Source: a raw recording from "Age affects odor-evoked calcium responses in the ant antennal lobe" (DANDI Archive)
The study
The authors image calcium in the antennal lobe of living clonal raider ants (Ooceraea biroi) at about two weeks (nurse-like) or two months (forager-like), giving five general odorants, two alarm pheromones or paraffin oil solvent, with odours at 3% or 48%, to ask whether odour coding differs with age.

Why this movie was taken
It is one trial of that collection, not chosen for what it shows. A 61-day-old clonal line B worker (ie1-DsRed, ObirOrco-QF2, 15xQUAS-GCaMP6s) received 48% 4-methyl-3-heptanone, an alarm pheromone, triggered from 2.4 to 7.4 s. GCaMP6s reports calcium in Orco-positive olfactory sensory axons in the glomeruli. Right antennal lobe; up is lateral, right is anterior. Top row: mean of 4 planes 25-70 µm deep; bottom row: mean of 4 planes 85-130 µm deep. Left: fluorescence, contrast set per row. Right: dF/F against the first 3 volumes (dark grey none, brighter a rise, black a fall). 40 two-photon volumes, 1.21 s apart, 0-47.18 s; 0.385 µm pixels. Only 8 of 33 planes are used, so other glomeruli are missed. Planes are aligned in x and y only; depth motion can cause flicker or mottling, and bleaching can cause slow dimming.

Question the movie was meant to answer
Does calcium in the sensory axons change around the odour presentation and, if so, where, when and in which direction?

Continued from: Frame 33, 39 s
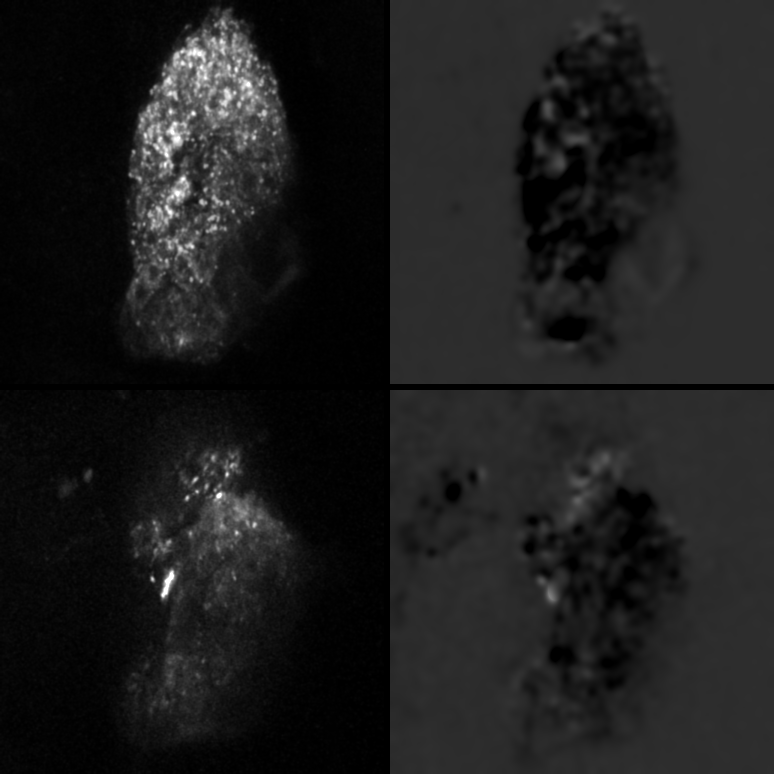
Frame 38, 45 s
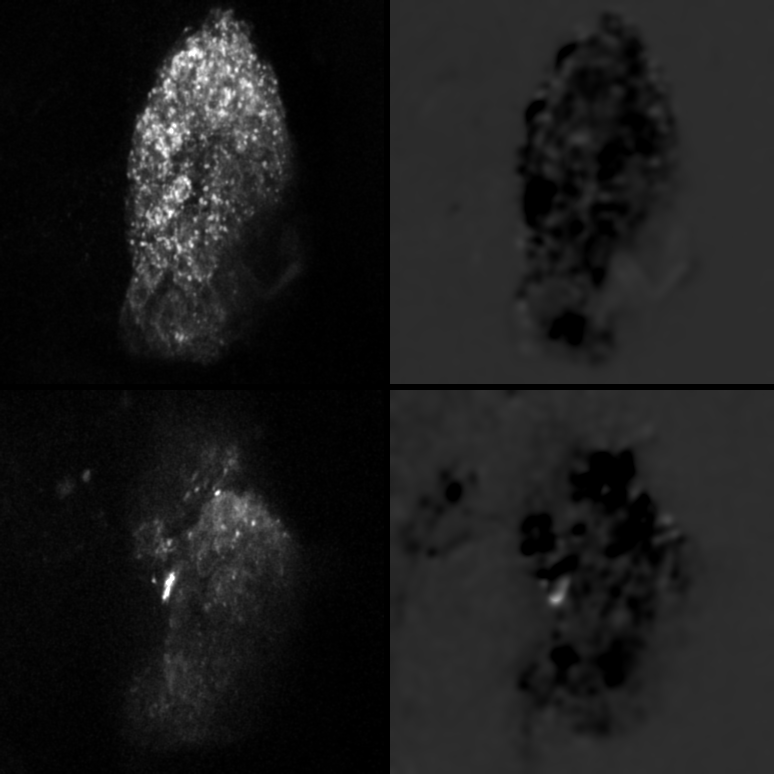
The lateral deep patch stays close to the reference through 42 s, then falls to about 30% below it within one volume by 44 s and stays there at 45 s, most likely because tissue shifts rather than because calcium drains away. Its puncta dim in the fluorescence, but the posterior deep terminals and medial deep neuropil also darken, while the streak at the posterior margin gains signal. Calcium clearance alone would not readily produce such a fast, distributed change with opposite signs, though it could contribute within the patch.

The superficial lobe's losses rearrange at 44 s and ease by 45 s as its puncta return, with a ring-like glomerular outline sharpening centrally. This broadly repeats the 11-15 s sequence, so the patch's level depends largely on brain position.

The anterior deep glomerulus sits steadily about 25% above its surroundings throughout and does not join this fall, which again sets it apart from the moving patch. Nothing here shows inhibition or a new response some 37 s after scheduled offset.

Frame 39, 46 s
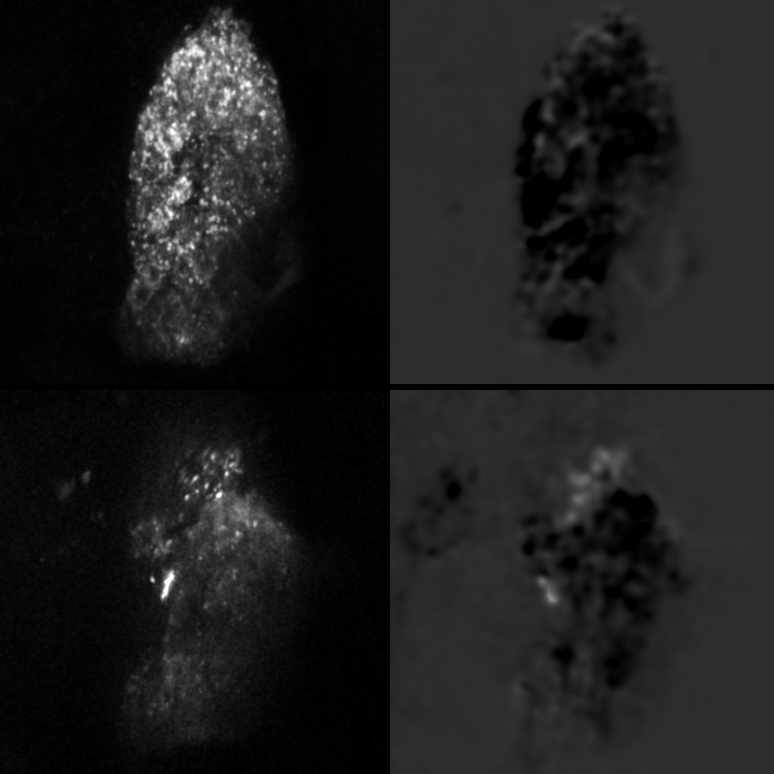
The lateral deep patch swings from about 30% below the reference to 10% above it within one volume, most likely because the brain shifts again and brings its bright puncta back into the imaged planes. As those puncta return, the deep neuropil just beneath them dims and stays strongly negative, the posterior deep terminals' losses ease, the posterior-lateral strip jumps upward, and the superficial lobe's losses deepen along its posterior side. Opposite changes in neighbouring terminals and at both depths suit displacement better than one receptor class firing. A spontaneous calcium burst within the patch could still contribute.

This repeats the 15-17 s swing, nearly 39 s after scheduled odour offset, and shows that puncta brightening inside a stable outline is no proof of calcium entry in this patch.

The anterior deep glomerulus does not rise with the patch. Its remaining excess is small, so its sensory axons are probably near rest, with their earlier pheromone response almost over.

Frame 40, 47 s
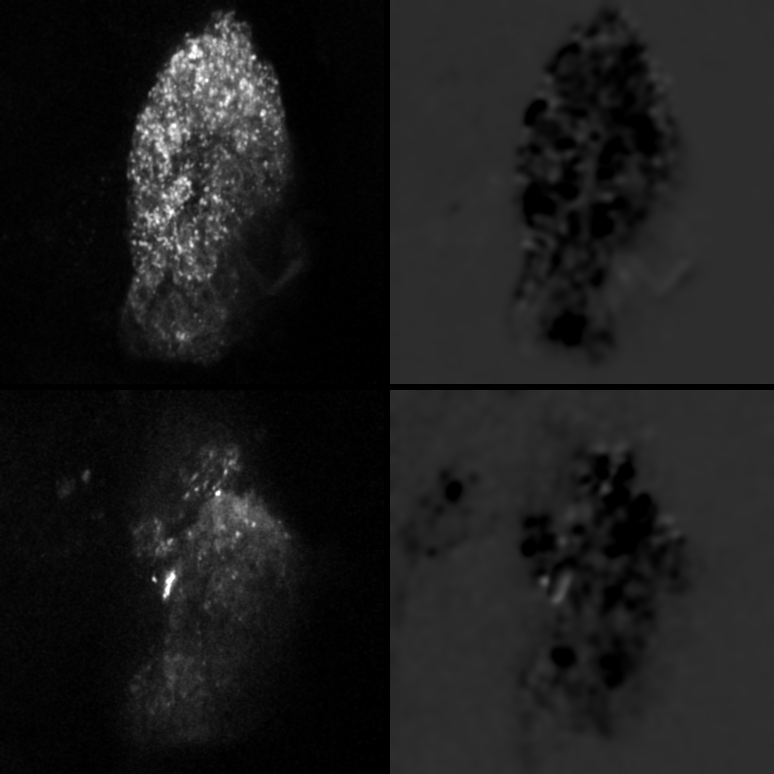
The lateral deep patch falls from above the reference to mostly well below it within one volume, most likely because the brain shifts again and carries its bright puncta partly out of the imaged planes. GCaMP6s would not readily lose that much signal in about 1.2 s, and the fall is patchy, leaving faint rises along the patch's lateral edge. Meanwhile the superficial lobe's posterior losses break up as its puncta return, faint rises reappear along the deep lobe's anterior rim, and the displaced tissue anterior to the superficial lobe changes from a ring to a V.

One compact loss at the superficial lobe's medial end, about a third below the reference, persists through this shift. The same region also dims in this ant's ethanol trial, so bleaching or lasting displacement is likelier there than pheromone-driven inhibition.

The trial ends with the patch having crossed the reference repeatedly without a new trigger. The pheromone response lies elsewhere, in the few spots that rose together at 8 s. Of these, the anterior deep glomerulus is now dimmer than at the start but still slightly above its surroundings, and the superficial anteromedial and posteromedial spots remain about 40% above theirs.

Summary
Olfactory sensory axons carry odour-evoked spikes from the antenna to antennal lobe glomeruli, where calcium entry triggers transmitter release and GCaMP6s brightens. Here the pheromone response is sparse, late and long. A small anterior deep glomerulus and three small superficial spots (anteromedial, medial and posteromedial) all rise in the volume at 8 s, five to six seconds after the trigger. The deep one reaches about 75% above the surrounding neuropil by 11 s, stays near that level to about 23 s, and falls to 20-30% by 36-39 s. The medial spot is back near its starting level by about 25 s, while the other two superficial spots remain raised at the end. The largest signal, in a lateral deep patch, behaves differently. It rises before and at the trigger (0-2.4 s), peaks at 4-5 s, and later swings above and below the reference without a new trigger (15-17, 23-24, 29-35 and 44-47 s), together with neighbouring strips and superficial losses. This is mostly the brain shifting in depth. Most superficial terminals show rearranging losses without recruitment.

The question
Yes: calcium in the sensory axons most likely rises at four small sites, starting at 8 s, around the scheduled odour offset. The same four places rise at about the same time in a second pheromone trial of this ant and do not in its ethanol trial, and they do not follow the patch's swings. In another ant given this pheromone, an anterior deep glomerulus also rose, from about 5-6 s, and stayed raised; a third ant showed no comparable deep rise. The delay probably includes odour travel to the antenna. The lateral deep patch's early rise should not be counted as odour-driven: it began before the trigger and did not recur at onset in the second trial. There is no widespread recruitment and no convincing inhibition in these planes; unimaged glomeruli remain untested. Solvent trials, more repeats and depth correction would firm this up.

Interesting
1. The anterior deep glomerulus outlasts a 5 s odour pulse by more than 20 s. Odour lingering at the antenna, prolonged receptor firing or slow calcium clearance could sustain it. Confidence in a real response is fairly high, but not in what prolongs it. Measuring odour at the antenna with a photoionisation detector while recording antennal spikes would separate these. The anteromedial superficial spot may partly be blurred light from this glomerulus, which single-plane traces would test.

2. The brain seems to revisit similar positions: the 11-15 s sequence broadly recurs at 39-45 s, and the lateral patch's 15 s low recurs at 44-45 s. Muscle contraction, haemolymph pumping or antennal movement could drive this, perhaps as part of an alarm response. I am fairly confident of movement, but not of its cause. Filming the antennae and body during odour and solvent trials would test this.

3. A compact loss at the superficial lobe's medial end persists from about 11 s to the end and deepens whenever the brain shifts most. The same region dims in this ant's ethanol trial, so local bleaching or lasting displacement is likelier than lowered calcium. A calcium-insensitive label in the same axons and no-odour trials would test it.

